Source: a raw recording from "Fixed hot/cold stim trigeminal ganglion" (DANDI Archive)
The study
The authors use two-photon calcium imaging in larval zebrafish while flowing water is warmed and cooled, to ask how neurons of the trigeminal ganglion (head somatosensory neurons) and lateral hypothalamus respond to hot and cold.

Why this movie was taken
It is one of many recordings, with several planes per fish, each given its own run of a fixed sequence; it was not chosen for what it shows and may be uneventful. Larva 6 days post fertilisation, nac -/-, Elavl3-H2B:GCaMP6s: neuronal nuclei brighten as calcium rises. The file name says 'vglut', possibly a second label. Single panel, one plane aimed at the trigeminal ganglion; neighbouring brain and ganglia may be included. 0-1073 s, 198 frames, 5.4 s averaged per frame, so brief events are blurred. Pixels 0.434 µm (field about 167 µm). Fixed contrast, light smoothing; no motion or bleaching correction; sideways or depth shifts can mimic activity. Water: 24.5 °C at 0 s, 18.8 at 79 s, 24.6 at 106 s, 30.1 at 167 s, 28.1 at 195 s, 33.0 at 224 s, about 32 until 309 s, 18.3 at 414 s, held to 499 s, 24.5 at 544 s, 31.7 at 665 s, held to 734 s, 24.2 at 869 s, 18.0 at 971 s, 28.1 at 1010 s, 24.9 at 1053 s, 30.2 at 1073 s.

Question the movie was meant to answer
Does nuclear fluorescence change with water temperature, and if so in which cells and when?

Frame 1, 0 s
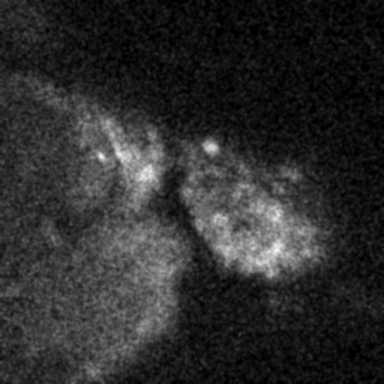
The compact oval body outside the brain is probably the trigeminal ganglion, whose neurons sense touch, chemicals and temperature over the head. A dark cleft separates it from the larger, dimmer tissue alongside, which is probably brain, with a brighter band of cells or fibres along its margin. From work in other animals and in zebrafish, each ganglion neuron sends one branch to free endings in the skin and another into the hindbrain. Thermally gated channels depolarise the skin endings. In larval zebrafish Trpv1 is described as a heat receptor of nociceptive neurons (PMC12633415), but the cooling receptor is less certain because zebrafish lack TRPM8 (PMC6382835). Spikes then open voltage-gated calcium channels, and calcium reaching the nucleus brightens H2B-GCaMP6s, which rises and decays over seconds.

The experiment swings the water between about 18 and 33 °C to ask which neurons follow heating, cooling, absolute temperature or the rate of change.

At 24.5 °C, before any swing, the ganglion shows modest, patchy fluorescence, stronger toward the end farther from the forward-most isolated bright nucleus-sized spot at its other pole (the larva's orientation is assumed). That spot could be a neuron with raised resting calcium, high reporter expression, or a second label. One frame cannot separate these, so this serves as the baseline against which each cell must change.

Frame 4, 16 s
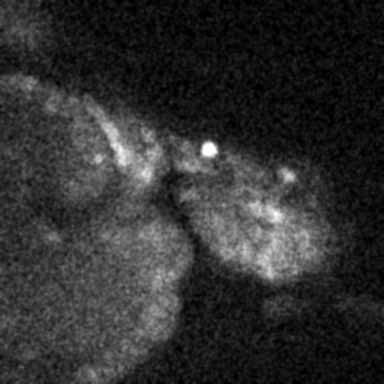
The ganglion is mostly being sampled at a slightly different depth, so no cell can yet be called cold-responsive, although the water may already be cooling toward 18.8 °C. Over 16 s the isolated spot at the ganglion's forward pole brightens steadily into a sharp, round, nucleus-sized body, and a second spot emerges at the outer margin. A calcium rise in two cooling-activated neurons could look like this, since H2B-GCaMP6s accumulates signal over seconds.

However, the anatomy changes with them: a small cell cluster comes into view beside the first spot, the ringed nucleus inside the ganglion is lost, the brain's edge alters its contour, and faint tissue appears beyond the ganglion. Calcium cannot do that; the larva or its mount probably settled or moved as flow or temperature changed. The 0 s frame is therefore a poor baseline for individual cells. A response would have to reverse or recur with temperature while surrounding structures stay the same.

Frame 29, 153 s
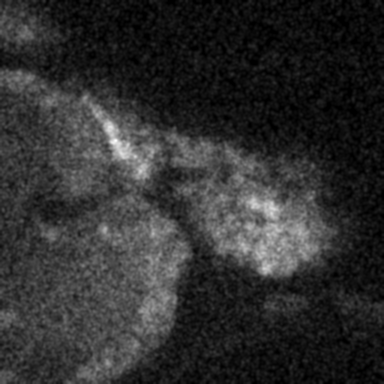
A few neurons along the ganglion's forward and outer margin probably respond to this first cooling, one after another. The nucleus at the forward pole fades from 43 s and is lost by about 65 s while the sampled depth hardly changes, so its calcium is probably falling as the water cools further. As it goes, a second forward-margin nucleus brightens from 54 s and peaks at 81 s, close to the coldest point near 19 °C. A dimmer neighbour joins it at 65 to 87 s, and a cell on the brain's bright band lights from 65 to 92 s. Neurons with staggered cooling thresholds could give this order.

The two late ganglion cells are gone by 92 s and the outer spot fades from 49 s to nothing at 92 s, as the water rewarms. The tissue begins to change depth near the coldest point and moves strongly during rewarming, so their shut-off may be loss from the plane as well as falling calcium. The mount probably shifts with temperature, so recurrence at matched depth is needed to confirm the responses.

The ganglion's central bright nuclei persist, and it shows no general brightening with warming to about 27 °C.

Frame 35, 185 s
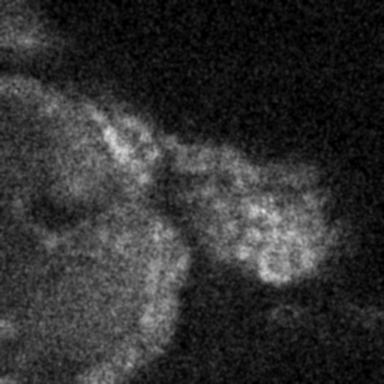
A group of neurons on the side of the ganglion farthest from the brain brightens together as the water is warmed, the best evidence for a heat response so far. At 158 s, near 29 °C, several nuclei brighten and that side of the ganglion gains about 15% in mean fluorescence although the sampled depth has hardly changed from 153 s. At 163 s the gain reaches about 20% over earlier frames at the same depth. Heat-gated channels in their skin endings, perhaps including Trpv1, could be driving this rising-ramp burst.

At 163 s the tissue shifts in depth, marked by a small brain spot that appears, and by 169 s, near the temperature peak, the group is dim. Nuclear GCaMP6s responses in larval zebrafish have been fitted with a decay of about 2 s (PMC7694941), so a loss within one 5.4 s frame does not itself exclude falling calcium. The larva may have moved in response to the heat, and touch-sensitive firing during that movement could add to the signal.

During the slight cooling that follows, a ring-like profile emerges at the ganglion's lower margin and another beside the brain's bright band, while nearby contours shift. That points to new cells entering the plane, not cooling responses.

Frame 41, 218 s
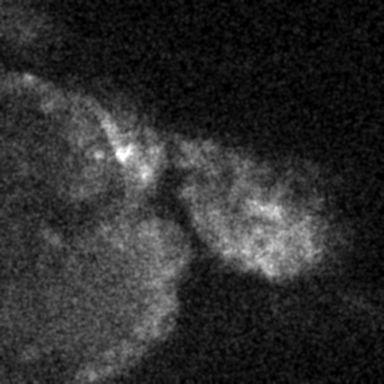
Neurons on the ganglion's side farthest from the brain brighten again during the second warming, which makes a heat response more likely. They stay unremarkable as the water falls to about 28 °C and begins to rewarm, then several nuclei stand out at 212 s, near 31 °C. The ganglion's outline and the ring-like profile at its lower margin still match 207 s, and the group is about 10% brighter than at the same depth in cooler water, so the rise is more than cells crossing the plane. Heat-gated channels in their skin endings could be driving spikes on the rising ramp.

By 218 s those nuclei are dim while the water is still warming. The lower ring goes too, the cleft beside the brain changes shape, and the small brain spot returns, so the tissue has jumped in depth. This repeats the sequence at 158 to 169 s: the group brightens first, then the tissue is displaced. The larva may be struggling in response to hot water, or the struggle and the firing may have a common cause. Because depth changes at the same moment, the dimming cannot be read as adaptation. The ganglion's central nuclei stay bright, with no ganglion-wide heat response.

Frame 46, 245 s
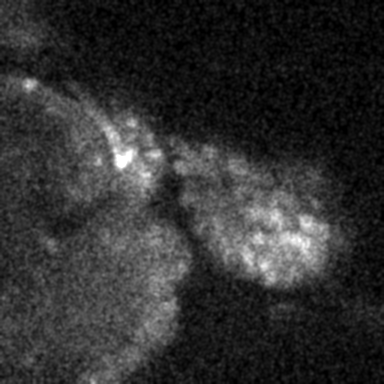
The outer ganglion neurons fire in brief bursts even though the water has stopped warming near 33 °C and settles around 32 °C, so they do not need a rising ramp. At 223 s, around the peak, the side of the ganglion farthest from the brain brightens for one frame, then is dim again by 229 s. At 239 s it is dim; at 245 s several of its nuclei stand out and its mean fluorescence is about 16% higher, although the sampled depth is almost the same in those two frames. Calcium therefore explains this rise better than movement.

Neurons tuned to hot water could burst repeatedly while the skin stays hot. Touch-sensitive neurons excited by a struggling larva could give the same pattern, because the tissue is also being displaced: it moves away in depth at the peak, returns by 239 s, and small cells beside the brain's bright band and at the ganglion's forward end sharpen at 245 s. The brain spot comes and goes with this displacement and serves better as a mark of depth than of activity.

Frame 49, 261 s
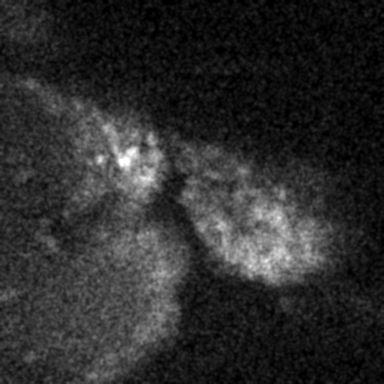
With the water holding near 32 °C, the outer ganglion neurons keep firing in short bursts rather than showing a sustained heat response. Their nuclei are dim at 251 s, brighten again at 256 s and are dim by 261 s, while temperature hardly changes. At 256 s that side of the ganglion is about 16% brighter than in cooler frames at the same depth, which nuclei slipping through the plane would not produce. Each burst is followed by a jump of the tissue in depth, after 245 s and again after 256 s, so the loss of signal mixes falling calcium with displacement.

A larva straining in hot water would fit: heat-driven spikes could trigger an escape attempt that moves the head, or the movement could excite touch-sensitive neurons. The cleft and the ganglion's brain-facing edge shift over the same frames, and ring-like nuclei become clearer along that edge. The small brain spot grows distinct by 261 s along with this shift, so it gives no evidence of a calcium rise. The ganglion's central nuclei stay visible throughout and show no clear rise.

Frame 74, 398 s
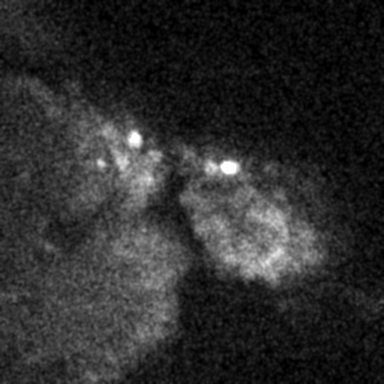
A neuron at the ganglion's forward margin gives a strong cold response, emerging from 354 s (about 27 °C) and far outshining its neighbours by 370 to 376 s, near 24 °C. It stays bright at 398 s, near 21 °C, when a dimmer nucleus lights beside it and another is bright at the brain's margin. These two ganglion cells lie, to within about 1 µm, where the pair lit at 54 to 87 s in the first cooling, and in the same order, so they are probably the same neurons with different cooling thresholds. The brain cell could receive their input. From about 376 s the sampled depth is nearly constant, which favours calcium.

Another forward nucleus, closer to the brain, brightens earlier, from 343 s to a peak at 359 s, and fades by 398 s; it may prefer the first fall from hot water. The forward-pole cell that was bright at the start stays dark, although the depth at 398 s matches that at 0 s, so it does not simply follow temperature.

Earlier, on the 32 °C plateau, the outer ganglion burst again near 288 to 294 s and at 310 s, each time followed by tissue displacement. It shows no general cold response.

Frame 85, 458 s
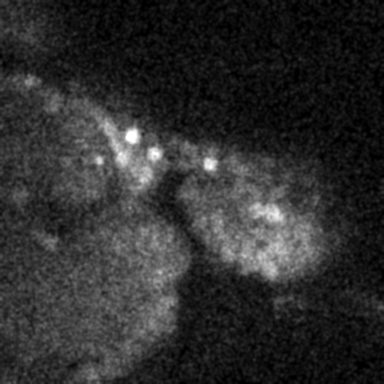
The neuron at the brain's margin shows a lasting cold response: its nucleus stays bright from 398 s through the hold near 18 °C and has dimmed little by 458 s. Continued cold-driven input could keep its calcium high.

The two forward ganglion neurons differ in timing. The first stays bright until 441 s, apart from a brief dip near 430 s, then halves by 447 s and is lost by 458 s. Its neighbour is bright by 419 s, is brightest at 452 s and outlasts it. The sampled depth is almost constant until the first cell begins to fall, so a faster-adapting cell beside a slower, more sustained one is the simplest reading. In other planes of this fish, recorded in separate runs of the same sequence, a cell at the first cell's position also fades before its neighbour or the brain neuron. The brightest nuclei reach the top of the displayed range, so small changes in them cannot be judged.

Another nucleus emerges beside the brain neuron from 425 s, but by 458 s the brain's band sharpens and the ganglion's interior changes too, so it may partly be entering the plane. The ganglion shows no general cold response.

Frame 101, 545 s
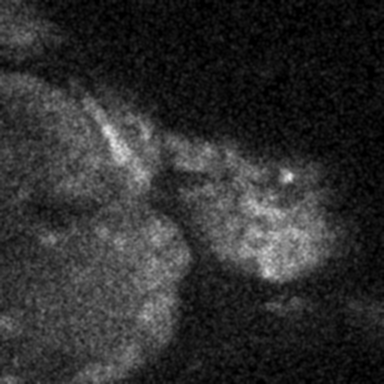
The cold-responsive cells dim late in the cold hold, but a change of depth at the same time prevents reading this as adaptation. The brain-margin neuron falls from 463 to 485 s, and the remaining forward ganglion neuron is faint at 479 to 485 s, with the water still near 18 °C. The tissue shifts between 458 and 479 s, and both cells partly recover at 490 to 496 s as it shifts slightly back. In a neighbouring plane of this fish, in a separate run, a neuron at the same brain-margin position stays bright until the water rewarms. Cold drive to this cell may therefore last through the hold, with adaptation unproven.

At 501 to 507 s a nucleus deep in the brain lights briefly just as the water begins to warm, possibly a cell driven by warming or released from cold inhibition. Rewarming to about 24.5 °C evokes no general ganglion response.

At 545 s one nucleus stands out at the outer margin, in the place of the outer spot seen at 16 to 87 s. The brain's band narrows and the central nuclei blur at the same time, so depth contributes. A neighbouring plane shows a matching cell bright at this stage of the sequence too, which supports real activity near 24 °C.

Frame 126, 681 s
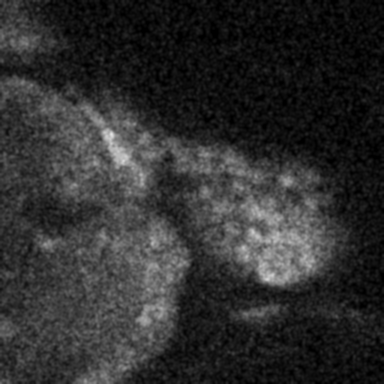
The ganglion shows no convincing heat response in this plane as the water warms slowly from 24.5 to about 31.7 °C. Its side farthest from the brain, which burst on the earlier, faster ramps, keeps a steady mean fluorescence here. In two neighbouring planes of the same fish, recorded in separate runs, such a burst did occur near the top of this ramp, so the outer neurons can fire on it but not reliably in each run or depth.

A small central group stands out modestly more from 610 s and most clearly at 626 to 659 s, then falls back by 681 s. Neurons driven by rising temperature could do this, but the sampled depth drifts and returns over the same period, and the faint tissue below the ganglion weakens at 637 to 659 s, so cells entering the plane explain it better.

The outer-margin nucleus that was bright at 545 s peaks at 550 s and is inconspicuous by 566 s, as the tissue moves in depth. A dimmer nucleus appears in nearly the same place at 681 s. At that moment, though, small nuclei sharpen across the ganglion and the tissue below changes shape, indicating another change of plane rather than coordinated firing at the heat plateau.

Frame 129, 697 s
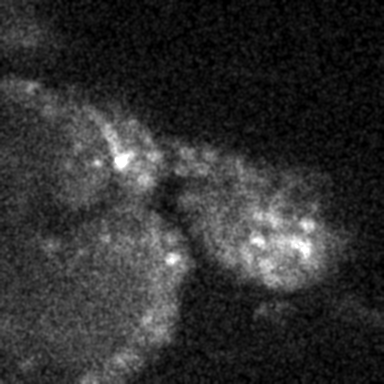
Ganglion and brain cells brighten together while the water holds near 31.7 °C, so no temperature change at that moment explains it. The outer-margin nucleus brightens sharply at 686 s, in the same place as at 545 s, while the ganglion's outline barely changes, which supports a brief calcium rise. It is faint by 692 s. Nuclear GCaMP6s can decay within one 5.4 s frame, so this could be falling calcium, but the tissue also begins to shift in depth.

Central and outer ganglion nuclei then strengthen at 692 s and stand out clearly at 697 s, when the outer ganglion is about 16% brighter than in cooler frames at the same depth. The signal is therefore more than new cells entering the plane. A cell at the end of the brain's bright band brightens over the same two frames, and a nucleus facing the cleft appears at 697 s. The tissue below the ganglion fades and the brain's edge changes shape, so displacement accompanies the firing.

Sustained heat may be driving these neurons, as it seemed to on the earlier 32 °C plateau, or the larva may be straining, which would move tissue and excite touch-sensitive ganglion cells together.

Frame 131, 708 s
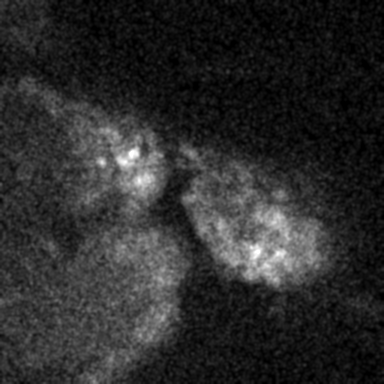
Many outer ganglion neurons and several brain neurons burst together during the heat hold near 31.7 °C. At 703 s two outer ganglion nuclei brighten well above their neighbours and roughly in place, and the ganglion's side farthest from the brain is about 36% brighter than in cooler frames at the same depth, the strongest such burst so far. Prolonged heat reaching their skin endings could load their nuclei with calcium, and touch-sensitive firing as the larva strains could add to it. Two compact nuclei light farther along the brain's margin while the cleft-facing one dims, so brain cells join the event and may receive this input or drive an escape attempt. Cells at the same brain-margin places brighten together during heat in another run of this fish, which favours activity.

By 708 s the outer and marginal brain nuclei are dim within one frame. The cleft widens, the brain's bright band breaks into separate nuclei and the ganglion's interior changes texture, so the tissue has been displaced, as after the earlier heat bursts. Displacement and fast calcium decay probably both contribute to the loss. Central ganglion nuclei remain visible but show no lasting, ganglion-wide heat response.

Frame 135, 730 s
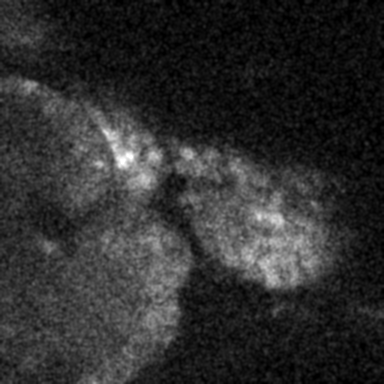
The ganglion shows no lasting general response as the heat hold near 31.7 °C nears its end, while the tissue settles gradually back in depth. The outer ganglion brightens weakly once more at 713 s, about 12% above cooler frames at the same depth, then returns to its usual level by 719 s. Its bursting therefore outlasts the strong event at 703 s but does not become sustained.

A nucleus at the ganglion's forward end, beside the brain, brightens from 708 to 719 s and remains distinct at 730 s. It is in the place of the early forward nucleus of the previous cooling, which peaked at 359 s. A slow rise would suit H2B-GCaMP6s in a neuron driven by prolonged heat. However, small neighbouring nuclei also emerge along the forward margin, the cleft changes shape, and the brain's bright band joins into a continuous line, so part of the rise could come from the change of plane. Whether the cell responds to heat or to cooling from it cannot be told yet.

Farther back, the brightest nuclei near the brain-facing edge lose prominence by 719 s, while a central pair becomes distinct and persists. Such opposing changes could reflect different firing, but more likely different cells being sampled.

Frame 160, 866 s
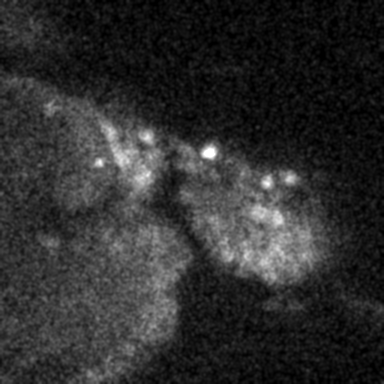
Individual neurons along the ganglion's forward and outer margin probably respond to cooling, since they brighten one after another as the water falls from about 32 to 24 °C. The outer ganglion bursts once more at 740 s, just as cooling begins and the water is still above 31 °C. The forward nucleus that was distinct at 730 s then strengthens from 751 s, is brightest at 779 to 806 s, and fades to near its surroundings by 850 to 866 s. The forward neuron of the 376 s response glows dimly around 795 to 822 s. The forward-pole neuron emerges from 828 s and far outshines every other cell at 844 and 866 s; it lies, to within about 1 µm, where the spot that opened the recording was, so this neuron is probably active again near 24 to 25 °C. Two outer nuclei and one at the brain's margin follow at about 844 s.

Cells tuned to different temperature ranges, some adapting quickly, would give such a relay. Meanwhile the ganglion's outline, cleft and central pair change little, so calcium is better supported here than on the fast ramps. Still, the brain's bright band loses its compact nuclei by 844 s, so slow drift could contribute. The ganglion's bulk stays unresponsive to the cooling.

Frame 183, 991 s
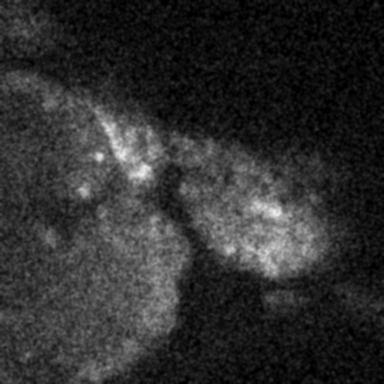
Neurons along the ganglion's forward margin continue their probable cooling relay. The forward-pole neuron that dominated at 866 s stays bright at 888 s, near 22 °C, but is fading by 899 s and faint by 910 s. Two adjacent neurons just inside it then take over, both very bright from 910 s, near 20 °C, and still at 926 s, near 18 °C. The outer pair is lost by 910 to 915 s. A brain-margin neuron brightens last, from 915 s, stays bright from 931 to 970 s at about 18 °C and fades as the water rewarms by 991 s.

The inner pair and the brain neuron lie, to within about 1 µm, where the three cells of the deep cooling lay. The same neurons therefore probably answer both coolings and in nearly the same order, which strongly favours different cooling thresholds over chance passage through the plane. The first of the pair is lost by 953 s, before rewarming and at nearly constant depth, so it probably adapts. The second dips at 942 s, returns at 953 s, then fades by 975 s. A forward nucleus partly returns at 948 s, so small shifts may still contribute. By 991 s these cells are quiet, and the ganglion's bulk shows no cold response.

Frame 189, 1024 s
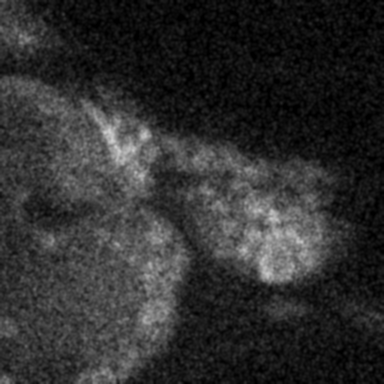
A few brain neurons on the inner side of the bright band probably fire briefly as this rapid warming begins. At 997 s, near 25 °C and rising, one nucleus that was faint at 991 s far outshines everything else in place, and a second appears beside it, while the ganglion's outline changes only slightly. Warming-driven input, or release from cold-driven inhibition, could produce such a burst. Both are lost or nearly lost by 1002 s. Nuclear GCaMP6s can decay in about 2 s (PMC7694941), so this may be falling calcium, although the tissue is beginning to shift. In a neighbouring plane of this fish, a nucleus in the same place lights at the same point of a separate run, which favours a response to warming.

From 1002 s the nucleus at the band's end fades, a dark gap opens within the brain, the ganglion's forward part broadens, and its central pair gradually loses definition. By 1024 s a ring-like profile occupies the ganglion's lower end, recalling the one during earlier warm phases. Depth drift after rewarming therefore recurs here, and the ganglion shows no general response to warming or to the near-steady water at 28 °C.

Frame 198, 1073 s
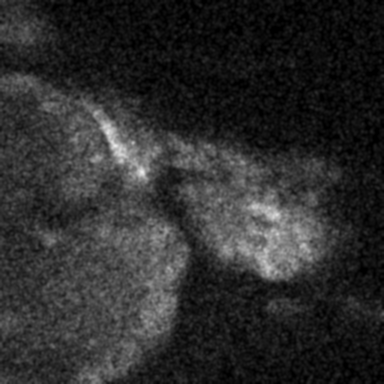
A few neurons probably respond to the modest cooling from 28 to 24.9 °C, again along the ganglion's forward margin and beside the brain. A nucleus next to the brain's bright band brightens from 1029 s, persists at 1040 s and is lost by 1051 s, as its neighbour strengthens. A ganglion nucleus at the forward margin lights abruptly at 1040 s, near 26 °C, and stays far above its surroundings through 1057 s. The tissue is moving in depth all this time, but the ganglion cell was dark at 1018 to 1029 s and bright at 1051 to 1057 s at similar depths, which favours calcium. It lies apart from the forward cells that lit in the deeper coolings. Responding this far above 18 °C suggests sensitivity to falling temperature, or to this temperature range, rather than absolute cold.

By 1068 s, with the water rewarming, the remaining two have faded. The band sharpens into a continuous line, the ring breaks up and the central group becomes prominent, so depth shifts as well and the cells' shut-off stays uncertain.

Overall, the movie supports sparse cooling responses that recur in the same forward neurons, and brief collective bursts of the outer ganglion in hot water that are tied to movement. It shows no sustained ganglion-wide response.

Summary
Trigeminal neurons sense temperature through free endings in the head skin. From other work, thermally gated channels depolarise these endings, spikes travel to the hindbrain, and calcium entering the nucleus brightens H2B-GCaMP6s. Two kinds of response stand out here against a mostly steady ganglion.

Cooling excited a few forward-margin neurons in order. A forward-pole cell was bright at 0 to 43 s and again at 828 to 899 s, near 21 to 25 °C. Two inner neurons lit at 54 to 87 s, 363 to 501 s and 899 to 958 s, and a brain-margin neuron joined in both deep coolings (from 386 and 920 s). Each returned to within about 1 µm of its earlier place. The small cooling from 28 °C brought another forward-margin signal at 1040 to 1057 s.

Hot water excited the side of the ganglion farthest from the brain in bursts of one to three frames, at 158 to 163, 212, 223, 245, 256, 288 to 294, 310, 692 to 703, 713 and 740 s, all above 28 °C. Each burst was accompanied or followed by a jump of the tissue in depth.

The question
Yes, in some cells. Cooling raises nuclear fluorescence in a few forward and outer ganglion neurons and at the brain's edge. The forward-pole neuron recurs in the first and final coolings, the inner pair in all three main coolings and the brain-margin neuron in both deep ones. Recordings of neighbouring planes of this fish show cells in matching positions lighting at matching stages. Heat raises it briefly in the outer ganglion, 6 to 36% above cooler frames at the same depth, and neighbouring planes show similar bursts almost only in hot water, with one exception during cooling near 24 °C. Whether heat itself or the larva's movement drives these bursts cannot be separated. A brain neuron also lit at the start of rapid warming (991 to 997 s), as in another run. No sustained ganglion-wide response appeared. Depth drift still makes the end of many signals uncertain, and the brightest nuclei reach the display limit.

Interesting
1. Forward-margin neurons lit in sequence in every main cooling, so they may have staggered thresholds, dividing the temperature range between them. Confidence is moderate. The forward-pole neuron stayed dark in the fast deep cooling, so threshold is not the whole rule; cooling rate or recent temperature may matter. Volumetric imaging with a red nuclear reference, using several cooling rates and steps, would test this.

2. One inner neuron faded before rewarming in both deep coolings (by 458 and 953 s), while the brain-margin neuron lasted longer, and in a neighbouring plane a matching cell stayed bright until rewarming. Fast-adapting and sustained cold signals may coexist. Confidence is moderate for the first and low for the second. Long holds at several cold temperatures, imaged in volume, would separate them.

3. Hot-water bursts and tissue displacement went together. Heat-driven spikes may trigger escape attempts, or movement may excite touch-sensitive neurons; in other work, 31.5 °C is mildly aversive to larvae (PMC12633415). Confidence is high for the coupling and low for its direction. Paralysing the larva, or filming its tail while imaging, would test this.

